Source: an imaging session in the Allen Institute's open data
# A motor cortex neuron earns water with activity it already had, in different company

A mouse was paid in water for raising the activity of one neuron in its motor cortex. Within eight minutes it was succeeding on nearly every trial, and the neuron was about four times as often above its threshold as at the start. Yet the neuron had been at least that active in a short recording before the task, when nothing was at stake. It fell quiet in the first trials, and came most of the way back with practice.

Its company had changed. The cell it had fired with at rest was now mostly silent, and other cells fired with it. It had also acquired a second burst, just after drinking, which earned nothing and delayed the next trial. Twice it went quiet again for two minutes, along with its new partners. This session suggests that control of one neuron depends on a state that it shares with a few other cells.

## The circuit and the task

The cells lie 125 micrometres below the surface of primary motor cortex, in upper layer 2/3. Excitatory neurons in this layer combine sensory, thalamic and frontal input, excite one another, and drive the deeper cells that send commands out of cortex. In this head-fixed, nine-month-old female mouse, excitatory cells carried the calcium indicator jGCaMP8s, which brightens after spikes. Seventeen hand-picked cells were followed at 19 frames per second, through 104 seconds without a task ("rest") and, three minutes later, 139 trials lasting 26 minutes.

One cell, the conditioned neuron, controlled a water spout. On each trial the spout withdrew and a tone sounded. Whenever the neuron's brightness exceeded a fixed threshold, the spout stepped closer, with a delay of about 0.12 seconds and faster the brighter the cell. Moving it 6 millimetres, about 11 steps, within ten seconds counted as a hit, and a lick then released water. After a pause for drinking, the next trial could not begin until the neuron had been quiet for half a second. The mouse scored 87 hits and collected 86 rewards, because the task was stopped just as the last hit was made.

Other work with this task shows that mice improve within tens of trials, and that the conditioned neuron increases its activity more than most surrounding cells (Daie and colleagues, 2026, bioRxiv preprint). Everything below comes from this one session unless stated otherwise. Activity is given as percent above each cell's own low baseline, and changes as points on that scale.

## Success needed no more activity than the neuron had shown at rest

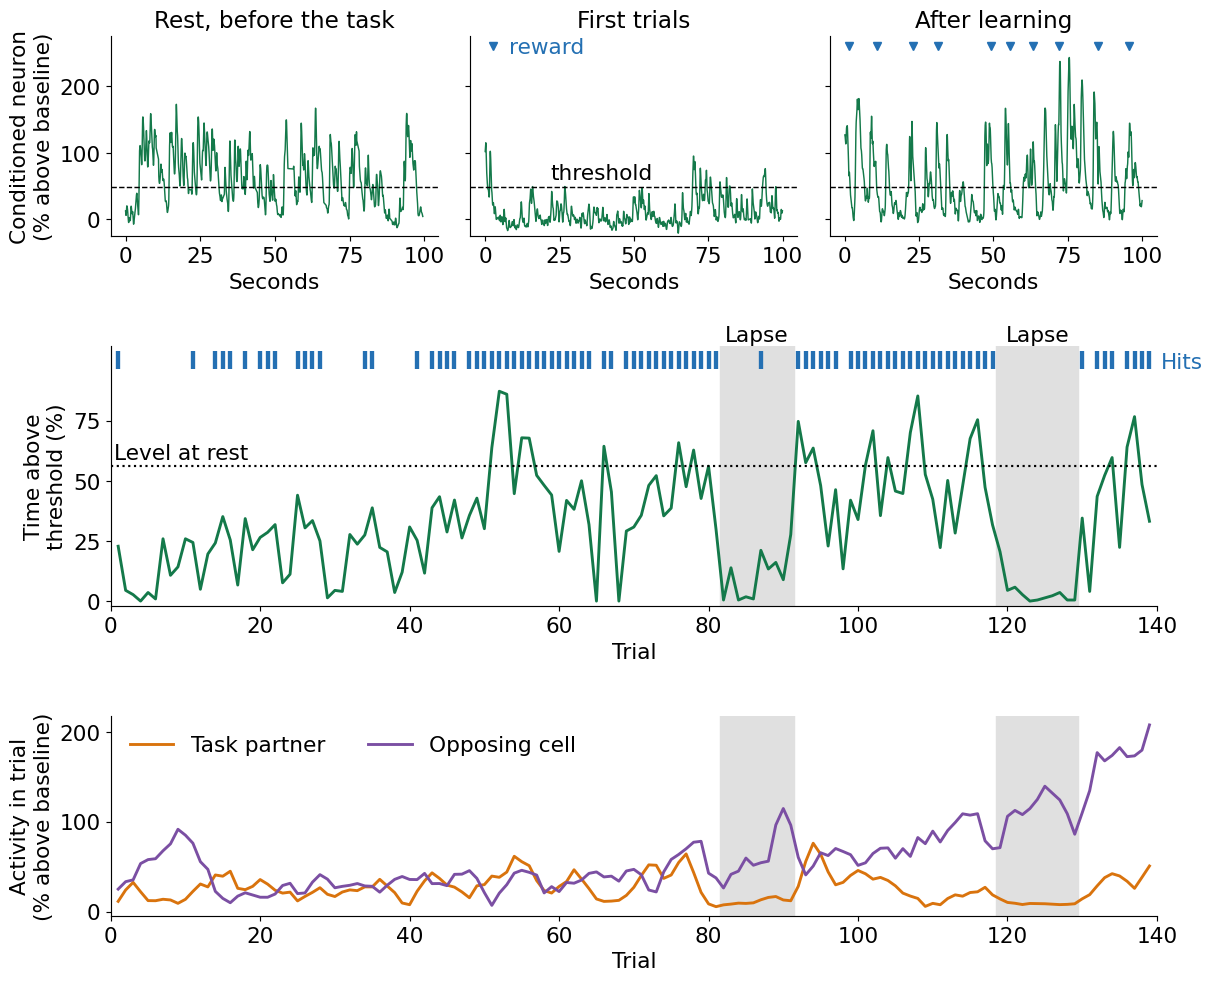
The top row shows the conditioned neuron at three stages, and the middle row follows it through every trial. At rest it spent 56% of the time above threshold. That much is by design, since the threshold is set near the middle of a cell's resting activity. The neuron was also chosen just after this recording, in which it was one of the two most active cells, so these 104 seconds may overstate its usual level. It was active as the first trial began, scored a hit in 2.3 seconds, and then subsided. Nine misses came in a row. Over the first ten trials it was above threshold only 11% of the time.

It recovered to 21% over trials 11 to 42, which yielded 15 hits. It then reached 43% over trials 43 to 81 and 50% over trials 92 to 118. These two successful stretches yielded 62 hits in 66 trials, with a median time of 4.0 seconds.

Its largest bursts were now about a quarter taller than at rest, but overall it did no better. Passed through an approximation of the spout's rule, its resting activity would have scored in 92% of ten-second periods. The figures are 79% and 88% for the two successful stretches, drinking pauses included, and 1% for the first ten trials.

A dimmer image does not explain the early fall, because four nearly silent cells kept their resting brightness to within about 3%. Nor does slow drift in brightness explain the recovery. The start of the task may have changed the animal's posture or attention, or an active spell may simply have ended. Either way, the cell was capable of enough firing all along. The circuit's problem was to supply the drive during trials.

## Different cells were active alongside it in the task

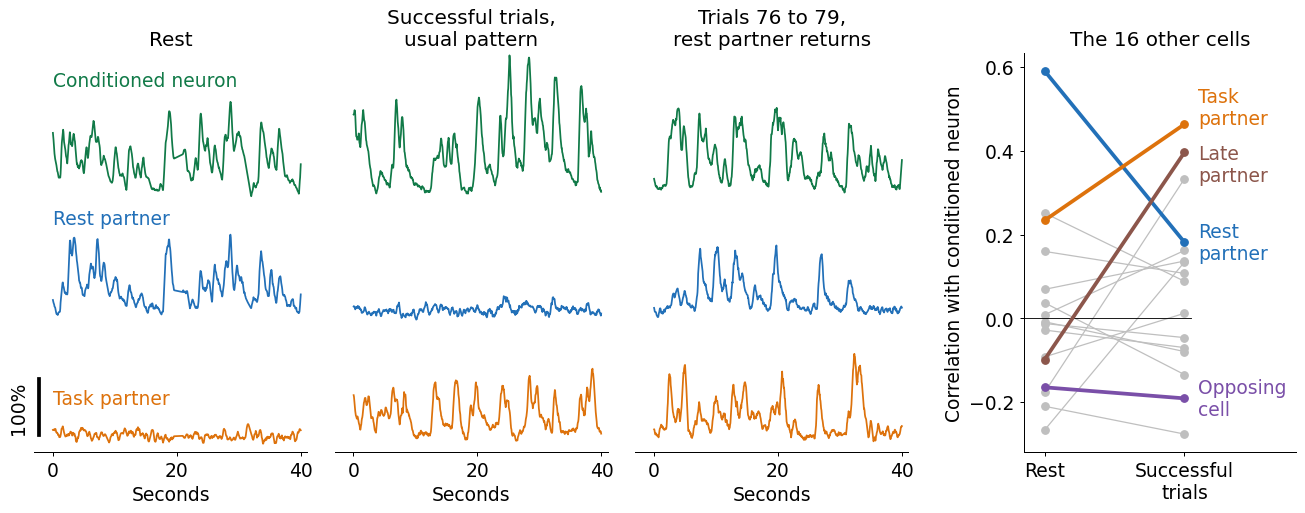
At rest, the conditioned neuron rose and fell with one other cell, its "rest partner". Their correlation was 0.59, and it was evident in both halves of the rest period. In the successful stretches it was only 0.18, and the rest partner's mean activity fell from 32% to 9%.

A second cell, the "task partner", did the reverse. Its activity rose from 4% at rest to 28%, and its correlation with the conditioned neuron doubled from 0.23 to 0.46. The conditioned neuron itself averaged nearly the same in the two conditions, 61% and 56%.

The old pairing was dormant rather than lost. For about 40 seconds, in trials 76 to 79, the rest partner became as active as it had been at rest. Its correlation with the conditioned neuron returned to 0.54, while the task partner's held at 0.45. These correlations therefore depend heavily on which cells happen to be firing.

The new pairings appeared at different times. During trials 11 to 42, while performance was still poor, the task partner was already coupled at 0.42. A third cell, the "late partner", was active during those trials but unrelated to the conditioned neuron, at −0.01. Their correlation within trials rose to 0.28 in the first successful stretch and 0.35 in the second.

Allowing for brain motion and shared background light barely changed the two main correlations, leaving 0.60 at rest and 0.45 in the task. Nor did the task partner merely respond to the approaching spout: its coupling was just as strong after rewards, at 0.47, when the spout had already arrived. And because the partnerships came and went, they are unlikely to be one cell measured twice.

One reading is that the conditioned neuron shares different inputs with different cells, and that the task changed which of those inputs were usually active. Daie and colleagues found that local connections change with this kind of learning. Here, correlations alone cannot separate altered synapses from a new movement that engages existing ones.

## A burst appeared that earned nothing

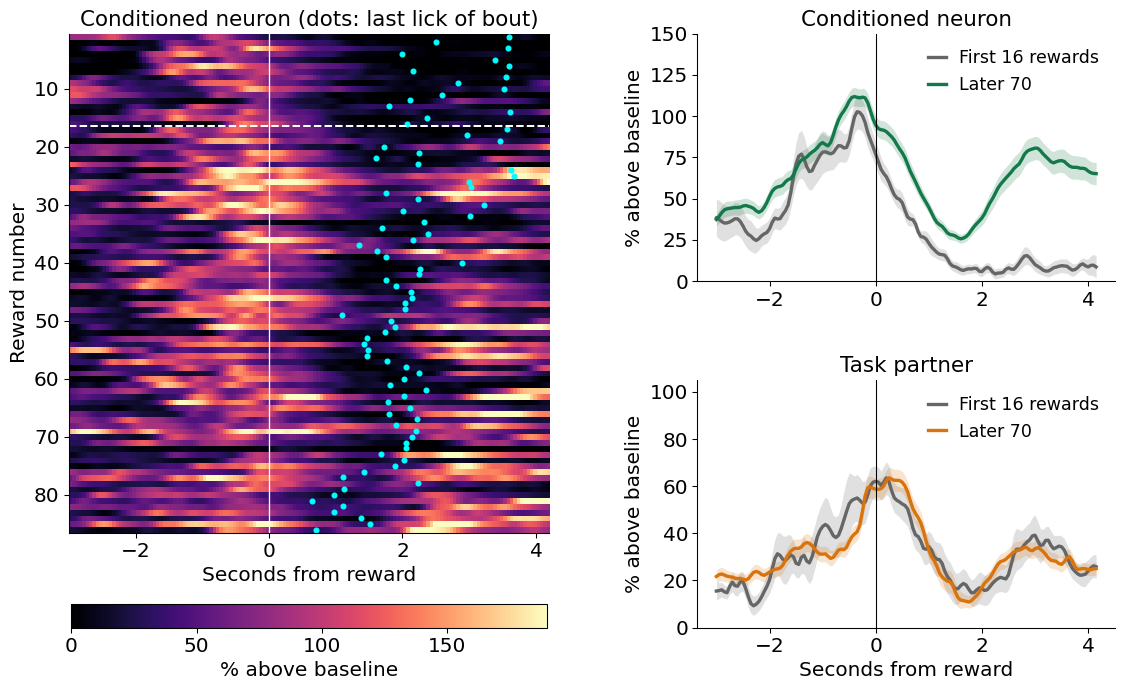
The burst that delivered the spout changed little with practice. In the second before reward, the conditioned neuron averaged 87% for the first 16 rewards and 101% for the later 70, a difference within chance. Some constancy is expected, since every hit requires about the same amount of activity.

The large change came afterwards. Early on, the neuron fell quiet during drinking and stayed quiet. Later it fell quiet and then usually fired again. Between 2.4 and 3.6 seconds after reward, its activity rose from 9% for the early rewards to 73% for the later ones, far more than the doubling seen within trials. This second burst became prominent around trial 50, soon after success became reliable. It typically began half a second after the last lick of the bout, and came later when licking lasted longer. The mouse sometimes licked again, but the burst averaged 60% even when it did not.

Licking bouts did shorten over the session, which could have uncovered a burst that was always possible. But among bouts of similar length, activity just after the last lick was still 15% early and 67% late (8 and 40 bouts, p = 0.001).

The burst had a cost, because the next trial waited for the neuron to settle. It delayed the next trial after 2 of the first 16 rewards and after 42 of the later 70. Those later delays added up to 146 seconds, or 13% of the remaining session, and the longest lasted 12 seconds. Daie and colleagues saw the same side effect of learning across mice.

The partners offer a clue to the burst's origin. Both were active at this moment from the early rewards onward, and neither increased with learning. The task partner averaged 33% early and 31% late. The conditioned neuron thus joined an event that was already happening in the circuit. My guess is that reward strengthened its response to an input that arrives both as the spout approaches and as drinking ends, perhaps with a movement of the face or forelimb. Strengthening that input would produce the rewarded burst and the unrewarded one together.

## Success came and went in episodes

Once learned, control was not steady. From trial 43 onward, a hit followed 87% of hits but only 35% of misses. The outcome switched 18 times, where a random ordering would give 38. Most misses fell in two lapses, shaded in the first figure. They lasted 116 and 127 seconds and held one hit in 21 trials. The conditioned neuron's time above threshold sank to 11% and 4%.

Its partners sank too. The task partner's activity within trials fell from 32% to 10%, and the late partner's from 23% to 6%. With only two lapses, the statistical support is modest (p = 0.03 and 0.06). Part of the fall is simply the missing activity around each hit, but in mid-trial both cells were still only half as active as usual. The field as a whole did not fade: no other cell lost more than a few points, and several gained.

The skill survived. The first trial after the first lapse was a hit in 2.2 seconds, and began a run of 26 hits in 27 trials. The behaviour hints at a loss of engagement. The mouse normally collected its water 0.12 seconds after the spout arrived. On the last trial before each lapse it took 15.7 and 0.65 seconds, although five other delays of 0.7 seconds or more led to no lapse. Even away from licking, the brain moved about a quarter less during lapses, suggesting a stiller animal.

Mice in sensory tasks are known to alternate between engaged and disengaged states that track arousal and movement (Hulsey and colleagues, 2024, Cell Reports). A similar switch may have withdrawn the input to this group of cells. The first ten trials also combined a quiet conditioned neuron with a still brain, so some of the early improvement may have been the mouse engaging rather than learning.

## A hit gave the next trial a head start

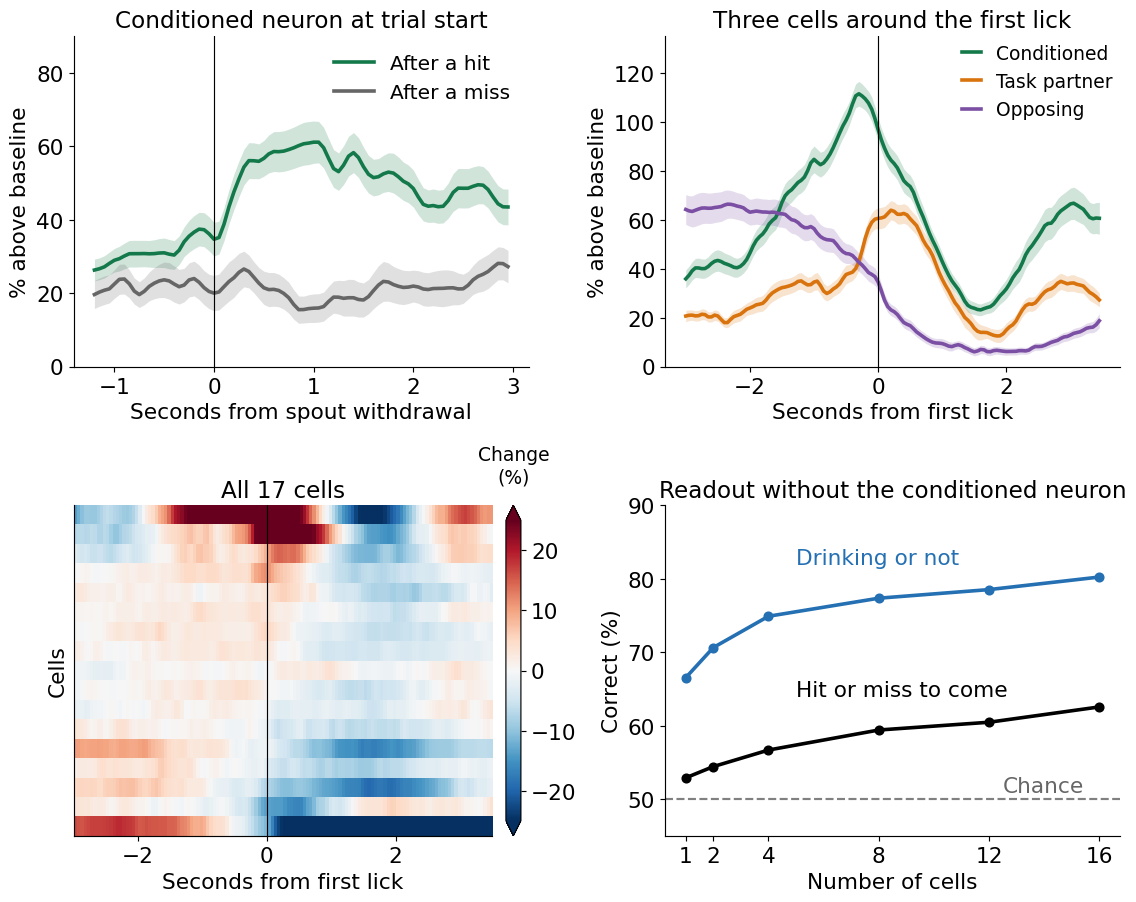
The upper left panel shows one way that successes could chain together. When the spout withdrew after a hit, the conditioned neuron jumped by 23 points, beginning within about 0.15 seconds. The task partner jumped by 20. After a miss neither showed a lasting rise, with changes of −1 and 0 points, although the same tone sounded.

The difference held among trials on which the neuron started from a similar level, so it is not just recovery from the enforced quiet period. It also held outside the lapses and the opening run of misses, with the spout making 2.9 steps in the first second after a hit and 1.6 after a miss. Twelve near misses, after which the spout also had a long way to withdraw, produced no jump. The jump after hits was 13 points early and 26 late, a difference within chance.

The probable trigger is the spout leaving the mouth, or the animal's reaction to that. This could give the circuit a positive feedback loop through the apparatus, in which one success supplies activity for the next. A larger second burst also preceded a faster next trial (rank correlation −0.34 with time taken), though a shared state of engagement would do the same.

## Cells divide before the first lick, then nearly all dim

The upper right and lower left panels show the moments around the lick. The conditioned neuron reached half its rise 1.2 seconds before the tongue touched the spout and peaked 0.3 seconds before, as the task requires. Three other cells, including the task and late partners, reached half their rise only 0.2 to 0.4 seconds before contact, and may be responding to the arriving spout or taking part in the lick. Four cells declined. The largest decline, 24 points before contact, belonged to an "opposing cell" that tended to be active when the conditioned neuron was not.

One to two seconds into drinking, 15 of the 17 cells were dimmer than their surrounding average, and none was reliably brighter. The median drop was 6.5 points. The conditioned neuron dropped by 22 and the opposing cell by 41. Cells that had moved in opposite directions before the lick thus fell quiet together, perhaps through local inhibition or a loss of drive as the rest of the body held still.

Licking shifted the brain sideways by about 1.5 micrometres. Similar shifts without licking dimmed the median cell by less than one point, and larger shifts during drinking did not deepen the dip. However, the opposing cell dropped by 27 points during shifts without licking, so it may be quieted by movement in general or be sensitive to displacement. And nearly silent cells dimmed by 4 to 6 points during drinking, so the small dips probably reflect surrounding axons and dendrites, or a change of focus.

This widespread dimming made drinking easy to read out, as the lower right panel shows. On held-out trials, one cell other than the conditioned neuron distinguished drinking from the start of a trial 67% of the time on average, where chance is 50%. Four cells reached 75% and sixteen reached 80%. Four nearly silent cells alone managed 74%, so much of this information is one shared signal.

The coming outcome was harder to read. In the first 0.9 seconds of a trial, the conditioned neuron predicted hit or miss with 79% accuracy, partly because that activity was already moving the spout. The other sixteen together reached 63%, worse than the 74% obtained by assuming that the previous outcome would repeat. Before the tone they did no better than chance. Daie and colleagues implicate cells that are active before the trial in learning, and a sample this small could easily have missed them.

## The opposing cell followed a slower course

The most sustained growth in the session belonged to a cell that had no control over reward. The opposing cell, in the bottom row of the first figure, averaged 37%, 34%, 57% and 115% in successive quarters of the trials, and 165% in the last ten. It had averaged 83% at rest, so much of this climb was a recovery. Four quiet cells crept only from 9% to 14%. Drinking still pulled the opposing cell down to 22% in the last quarter, so most of its rise could be switched off.

From moment to moment it ran weakly against the conditioned neuron, with a correlation of −0.30 within trials in the successful stretches. That makes it a tempting cause of the lapses, but it fits poorly. Compared with the ten trials on either side, it was 21 points higher in the first lapse and 6 lower in the second. It was most active in the last ten trials, eight of which were hits.

Its brightness did follow the brain's position along one axis from trial to trial (correlation 0.6), which could reflect either the animal's posture or the cell shifting in the image. Yet in a similar position in the first ten trials it averaged only 58%, so this cannot explain the whole climb.

By the end the mouse seemed to be losing interest in water. Licking bouts had shortened from 2.7 seconds early on to 1.0 second, and the last reward waited 19 seconds for collection. The opposing cell might reflect satiety or fatigue. However, it did not track bout length once their shared trend over time was removed, so this remains a guess.

## What remains open

The mouse sat in a tube, so the effect of running could not be measured, and no record of its pupil or limbs was available. The state that organised these cells may therefore be a posture or a small movement. The session does show that the same amount of activity in one neuron can accompany different patterns in the cells around it, and that this neuron's activity changed well outside the moment that was rewarded. Reward is the likely cause, but no comparison trials gave water regardless of the neuron. Video of the animal during the second burst, together with stimulation of the partner cells before and after learning, would help show whether the mouse found a useful movement or the cortex changed its connections.

